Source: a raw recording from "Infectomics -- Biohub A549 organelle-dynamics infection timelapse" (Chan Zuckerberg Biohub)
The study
The archive films live A549 human lung adenocarcinoma cells carrying fluorescent reporters, uninfected or infected with Zika or Dengue virus, in 3D over time on a label-free and light-sheet microscope. With this marker there are 30 Zika fields (MOI 5, five wells) and 6 uninfected fields (one well, no virus or vehicle).

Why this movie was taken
It is one field of the Zika set, well B6, not selected for what it shows; it may be uneventful. Left panel: fluorescence, green = G3BP1 (cytosolic; gathers in stress granules), magenta = pAL17 (viral infection reporter). From general knowledge, not the record, such flavivirus sensors are anchored in the endoplasmic reticulum and move into the nucleus once cut by the viral protease. Right panel: label-free phase of the same field, one plane. 55 frames, 30 min apart, 3 to 30 h after infection (taking the archive's 'hours post perturbation' as the first frame); 0.227 µm per pixel. Fluorescence is a projection that may miss part of the cells' depth, at gamma 0.7 with fixed contrast; bright parts can saturate. Bleaching, drift and focus are uncorrected. Fields of one well may overlap.

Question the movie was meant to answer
Do G3BP1 distribution, the infection reporter and cell appearance change over this period, and if so when and in which cells?

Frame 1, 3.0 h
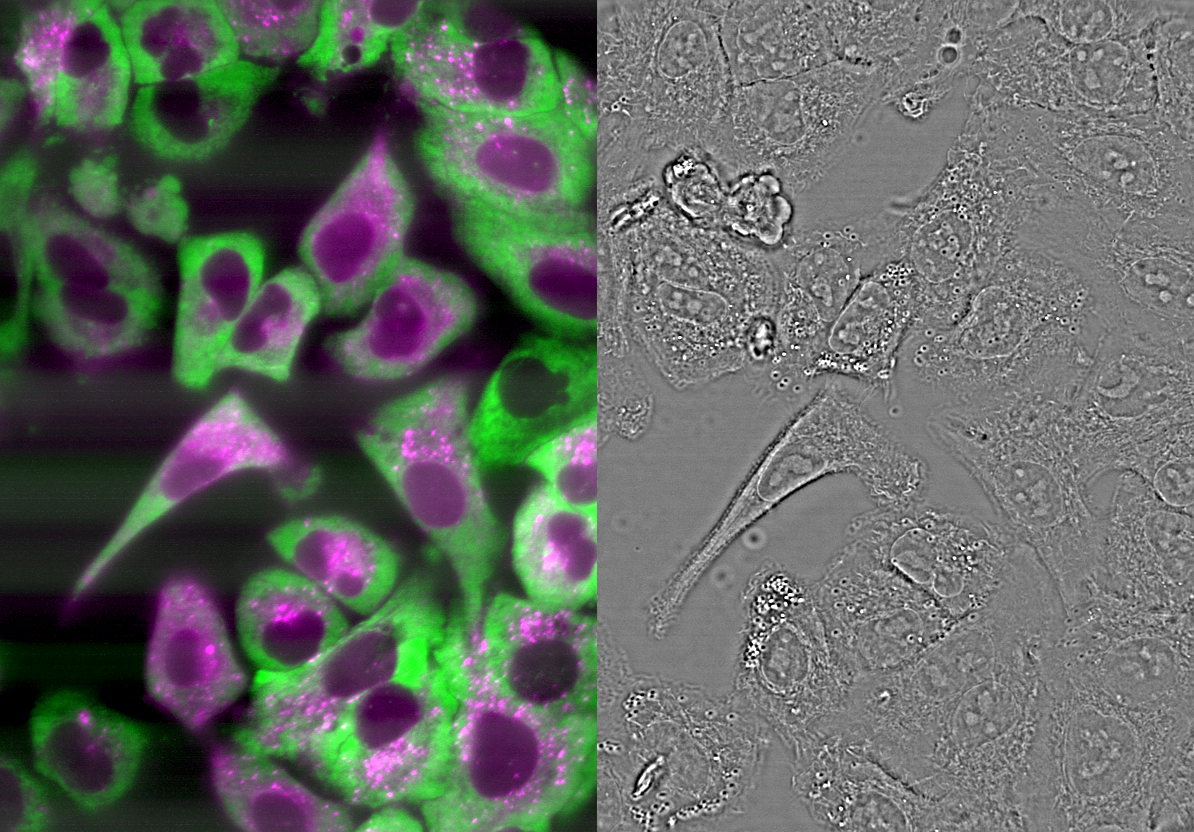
These A549 lung epithelial cells have been exposed to Zika virus for about 3 h and still look like a largely healthy, spread monolayer, with no sign yet of a stress response. G3BP1 is an RNA-binding protein that normally stays dispersed in the cytosol. When translation initiation stalls, it condenses with untranslated mRNA into stress granules, although flaviviruses are known from other work to suppress that assembly (PMC6613768). Here G3BP1 fills the cytoplasm smoothly and leaves the nuclei dark, so stress granules are not evident, and its level varies widely between neighbours.

The infection reporter pAL17 should stay on ER membranes until viral NS2B-NS3 protease, made from newly translated polyprotein, frees it to enter the nucleus. Most cells hold it outside the nucleus, as haze and juxtanuclear puncta. Uninfected fields of the same line carry the same puncta, so these are probably reporter in Golgi, lysosomes or aggregates rather than viral structures. A few nuclei, such as that of the broad tapering cell in the close-up, carry moderate signal. That could be leak, or out-of-focus cytoplasm in the projection, so it sets a baseline rather than proving infection.

In phase, most cells show intact nuclei with nucleoli and many refractile vesicles or droplets. A pinched pair of rounded, blebbing bodies of similar size is probably two daughters late in cytokinesis, though dying cells could look alike. The test is which cells later move reporter into the nucleus, and whether G3BP1 condenses.

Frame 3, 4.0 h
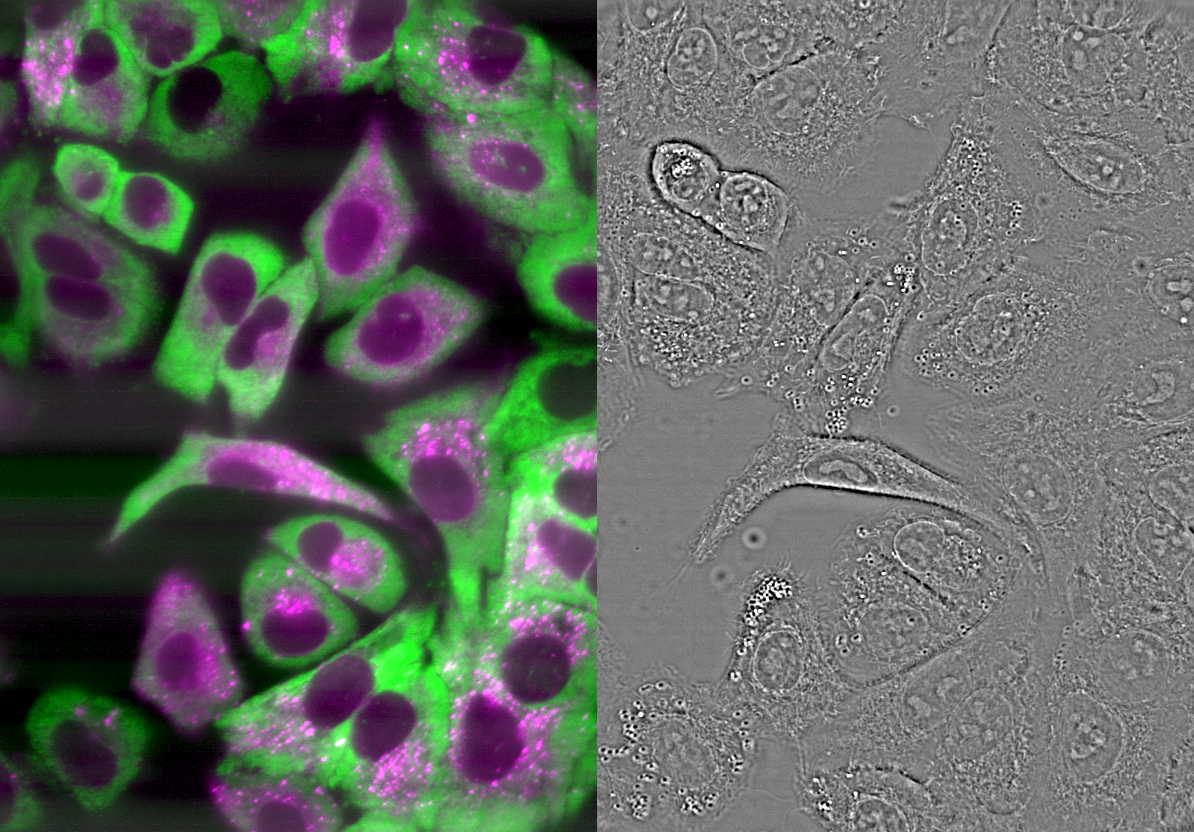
One cell completes division while others crawl, and neither marker yet shows a response to the virus. The paired blebbing bodies are daughters leaving cytokinesis: by 3.5 h they are two smooth, adjoining cells with G3BP1-free nuclei, and by 4 h nucleoli show in phase and one daughter is flattening. Blebbing is common in other cells as the cortex relaxes after mitosis. Their nuclei carry some reporter, which is weak evidence of infection because nuclear-envelope reassembly could trap any soluble reporter.

The tapering cell migrates toward its neighbours, extending its front along them while its thin rear process shortens, probably through actin-driven protrusion and myosin contraction. Its reporter stays brighter and punctate ahead of the nucleus, and its nuclear signal, about equal to the cytoplasm, does not rise.

Elsewhere G3BP1 remains smooth, without granules, and reporter puncta stay cytoplasmic. This fits too little viral protease so far, or cells that are not infected.

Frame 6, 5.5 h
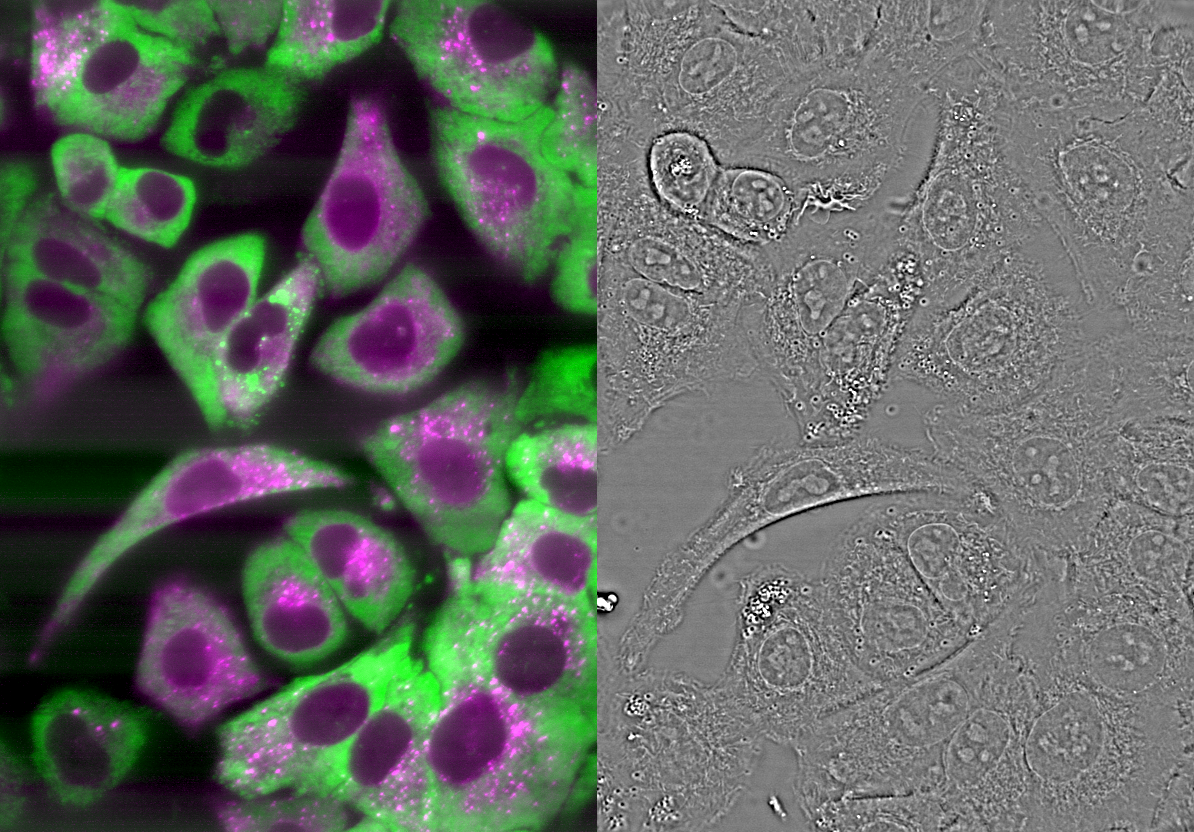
A single cell abruptly reorganises its G3BP1 while its neighbours do not. This narrow cell with a kidney-shaped nucleus, pressed against a bright neighbour, had smooth G3BP1 at 4 h; by 4.5 h bright clumps fill both ends, and by 5.5 h they include discrete, rounded foci over dimmer cytosol. This is compatible with stress-granule condensation as translation stalls. However, small G3BP1-containing blebs appear around its edge and refractile vesicles multiply in phase, so the foci may belong to general injury or early death. Its nucleus gains no reporter and stays well below its cytoplasm, so nothing ties this to viral protease; stress of another origin is equally possible.

The tapering cell reverses polarity: its former rear process lengthens into the open gap, with a small rounded tip at 4.5 h, while its other end draws back from its neighbours. One daughter blebs again at 4.5 h, then smooths but stays rounded. No nucleus shows sustained reporter gain.

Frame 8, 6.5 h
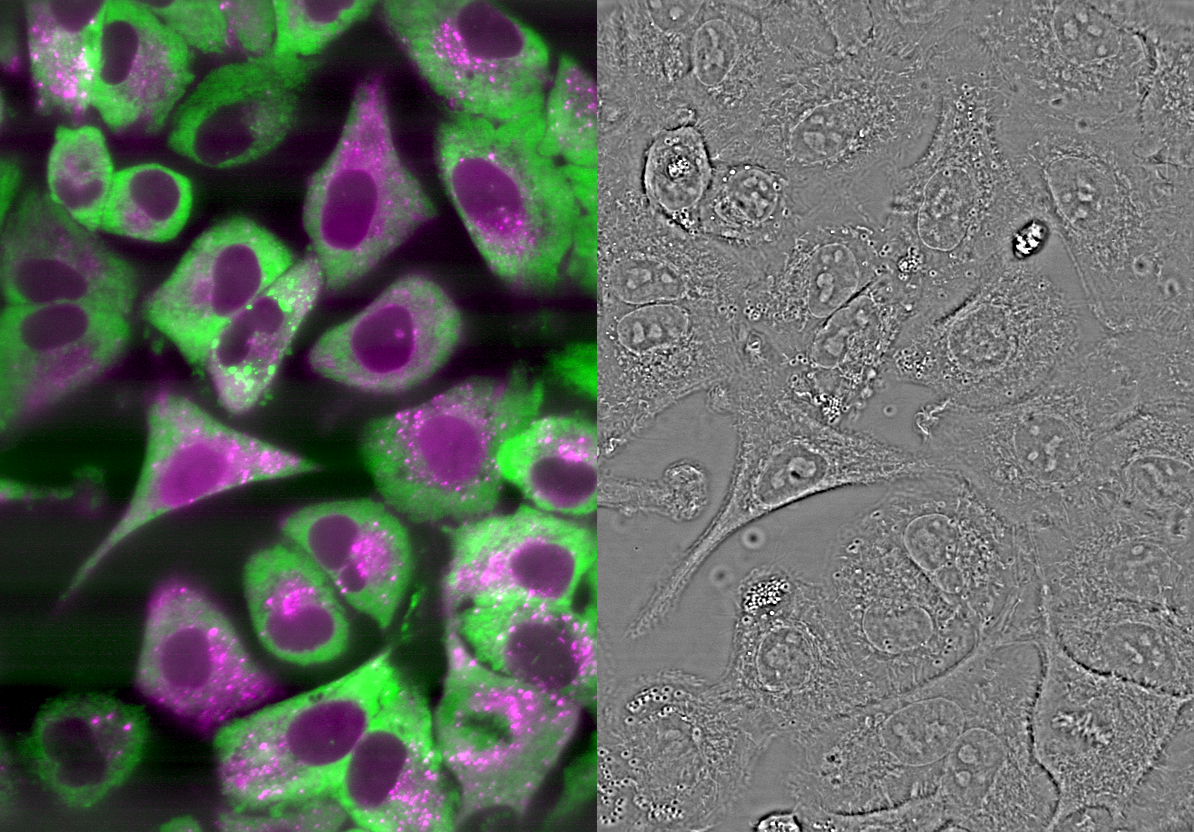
A cell at the edge of the dense cluster has entered mitosis. Its large nucleus was intact at 6.0 h; by 6.5 h the envelope has broken down, letting G3BP1 flood the nuclear space except for a ragged central band, which phase shows as condensed chromosomes gathering toward a metaphase plate. The cell has also drawn its borders away from its neighbours, as expected when adhesions loosen. Reporter puncta persist around the chromosomes, so any nuclear signal it shows after division will be ambiguous.

In the narrow cell, G3BP1 foci persist at both ends, and some become larger and rounder, probably by fusion. The cell stays attached with its nucleus intact, which argues against rapid death, but edge blebs persist and injury remains possible.

The tapering cell thins its long process and spreads a new protrusion toward the narrow cell. Its nuclear reporter looks somewhat brighter, perhaps early cleavage, but it still only matches the cytoplasm and a thicker cell body could do the same. No other nucleus clearly gains reporter.

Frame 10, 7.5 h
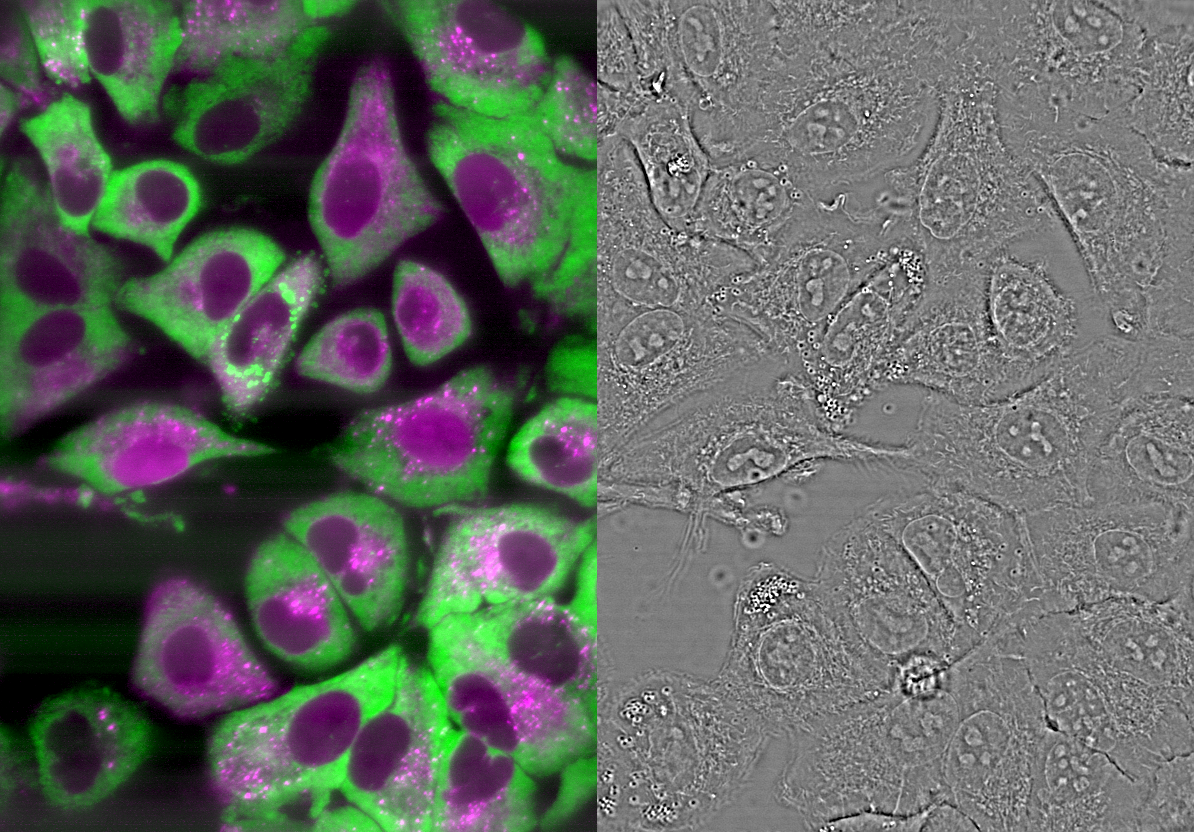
Two cells complete chromosome segregation, so the cycle is still running in at least part of this exposed population. The metaphase cell in the dense cluster yields two daughters with G3BP1-free nuclei by 7.0 h and nucleoli by 7.5 h. The oval cell beside the narrow one moves faster: its nucleus still excludes G3BP1 at 6.5 h, its chromosomes have parted in a furrowing cell at 7.0 h, and separate daughters are spreading by 7.5 h. At anaphase its midzone holds G3BP1 but little reporter, as expected if the spindle excludes ER membranes.

The tapering cell withdraws its long process, leaving thin retraction fibres. Its nuclear reporter rises at each time point and now exceeds the surrounding cytoplasm, strengthening the case for early viral cleavage, although compaction may contribute. Its G3BP1 remains smooth.

The narrow cell's G3BP1 condensates coalesce into irregular clumps beside the nucleus, while edge blebs and refractile vesicles persist. Stress and injury remain unresolved, still without clear nuclear reporter gain.

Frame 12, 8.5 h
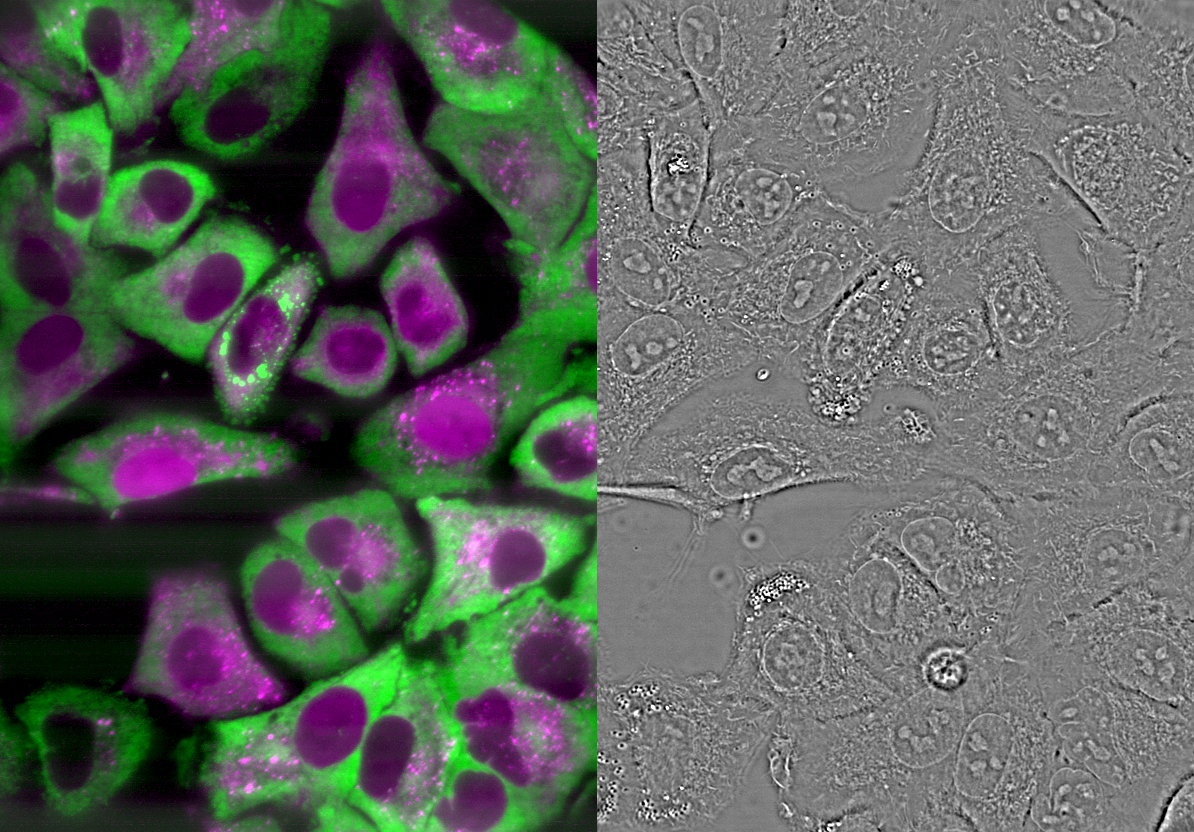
A second cell now appears to be joining the tapering cell in releasing reporter into its nucleus. In the broad cell to its right, ringed by reporter puncta, the nucleus carried moderate signal at 7.5 h and stands out clearly from the cytoplasm by 8.5 h. Both nuclei are now about twice as bright in reporter as their cytoplasm, having roughly matched it until 7.0 h; uninfected cells seldom reach 1.5-fold. The tapering cell keeps its strong nuclear signal while spreading out again and blunting its process, so compaction alone explains it less well. Neither cell was seen dividing, so viral protease cleavage is the likeliest reading. G3BP1 stays smooth in both, so this early signal comes without stress granules.

The large cell at the upper right enters mitosis: its nucleus loses definition at 8.0 h, and by 8.5 h G3BP1 has flooded the nuclear space while phase shows coarse, granular chromatin, as expected after envelope breakdown.

The narrow cell keeps its condensates, which shift from the cell ends to lie along the nucleus without shrinking overall. It remains attached and blebbing, and its nucleus stays below its cytoplasm in reporter, so its stress still looks separate from the cleavage signal.

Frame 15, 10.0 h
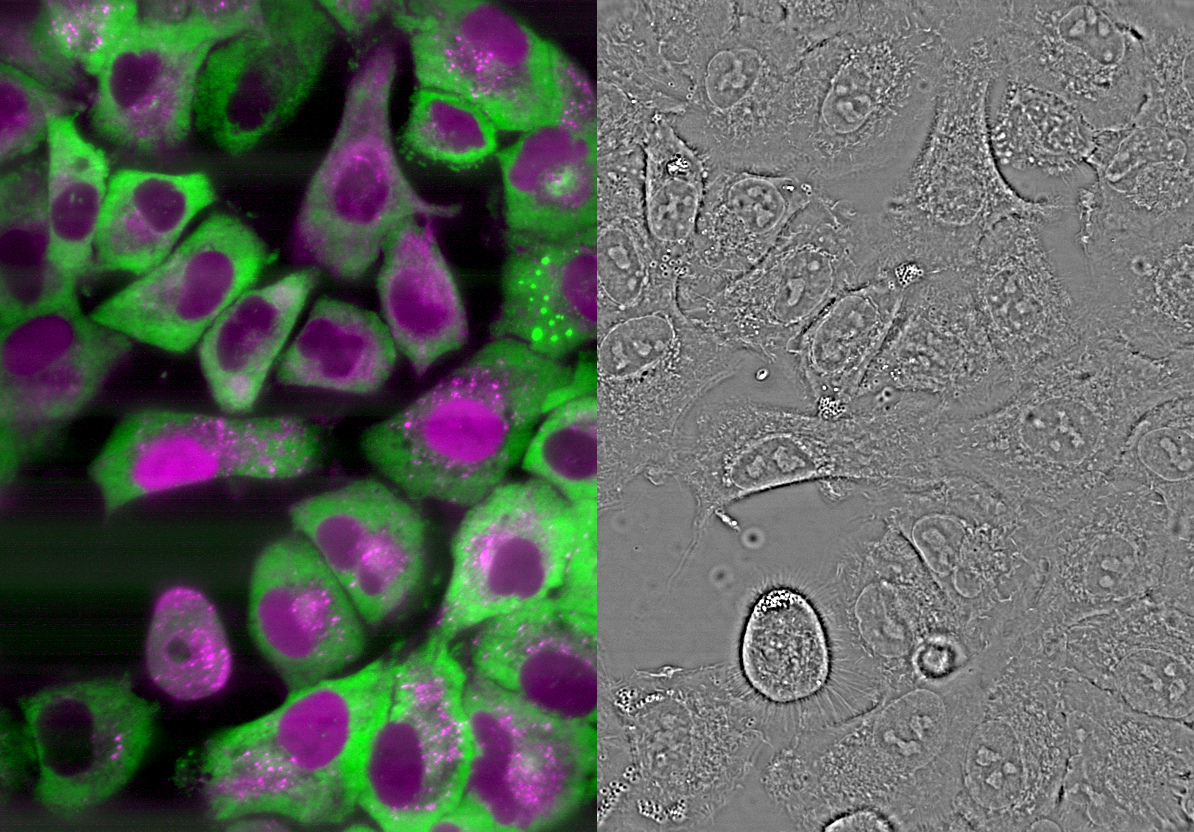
The narrow cell recovers: its G3BP1 condensates shrink to a few foci by 9.0 h and are gone by 9.5 h, leaving smooth cytosolic G3BP1, and its edge blebs disappear. Such reversal favours transient stress granules, dissolving as translation resumes, over early death. Its nucleus stays reporter-poor. A second cell, at the right edge of the field, was smooth at 9.5 h but holds many rounded foci by 10.0 h.

Viral cleavage spreads beyond the tapering and broad cells. A bright cell low in the dense cluster, with nuclear reporter no higher than its cytoplasm until 8.0 h, reaches about threefold by 9.5-10.0 h without dividing and with smooth G3BP1.

The large mitotic cell furrows at 9.0 h and forms two daughters with G3BP1-free nuclei by 9.5 h; one then compacts and blebs. The other gathers G3BP1 beside its nucleus, which is dented around the patch by 10.0 h. In other work G3BP1 collects with viral double-stranded RNA at Zika replication sites (PMC6613768), so this could be a replication compartment rather than a stress granule. Below the tapering cell, a cell low in G3BP1 loses its nuclear outline and rounds up by 10.0 h, leaving radial retraction fibres. Its smooth border suggests mitotic entry rather than apoptosis; whether it divides will test that.

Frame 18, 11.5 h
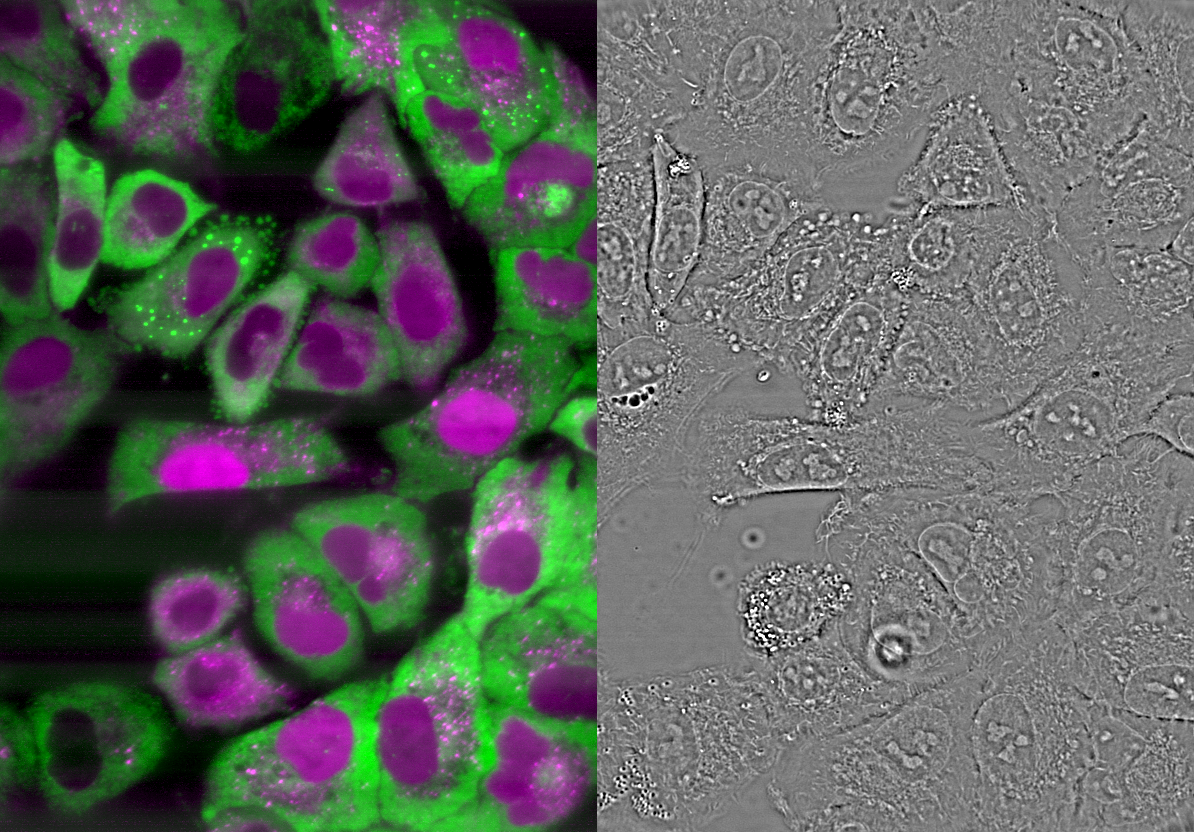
G3BP1 condensation now appears in cells whose reporter is starting to enter the nucleus. A cell in the central cluster keeps smooth G3BP1 until 10.5 h; by 11.0 h it holds many round foci over dimmer cytosol, as expected if dispersed protein is recruited into stress granules. Its nuclear reporter, level with the cytoplasm until 9.5 h, is by 11.5 h nearly twice as bright. Smaller foci appear by 11.5 h in an upper-right cell, as its nuclear ratio climbs from about 1.5 to 3. The coincidence suggests an early response to viral RNA or proteins before suppression takes hold, but G3BP1-containing blebs ring the central cell, so cortical injury remains possible. The tapering and broad cells keep strongly nuclear reporter and smooth G3BP1, so cleavage does not oblige granules to form.

In the upper-right daughter, the juxtanuclear G3BP1 patch grows and its nucleus wraps around it.

At the right edge, the foci-bearing cell leaves its position by 10.5 h. A smooth cell lies there by 11.0 h, but uncertain identity prevents calling this granule dissolution.

The rounded low-G3BP1 cell divides by 10.5 h, confirming mitosis; one daughter then blebs heavily. The tall cell above the cluster rounds up at 10.5 h and yields two daughters by 11.0 h; at 11.5 h the upper one has a few tiny G3BP1 foci.

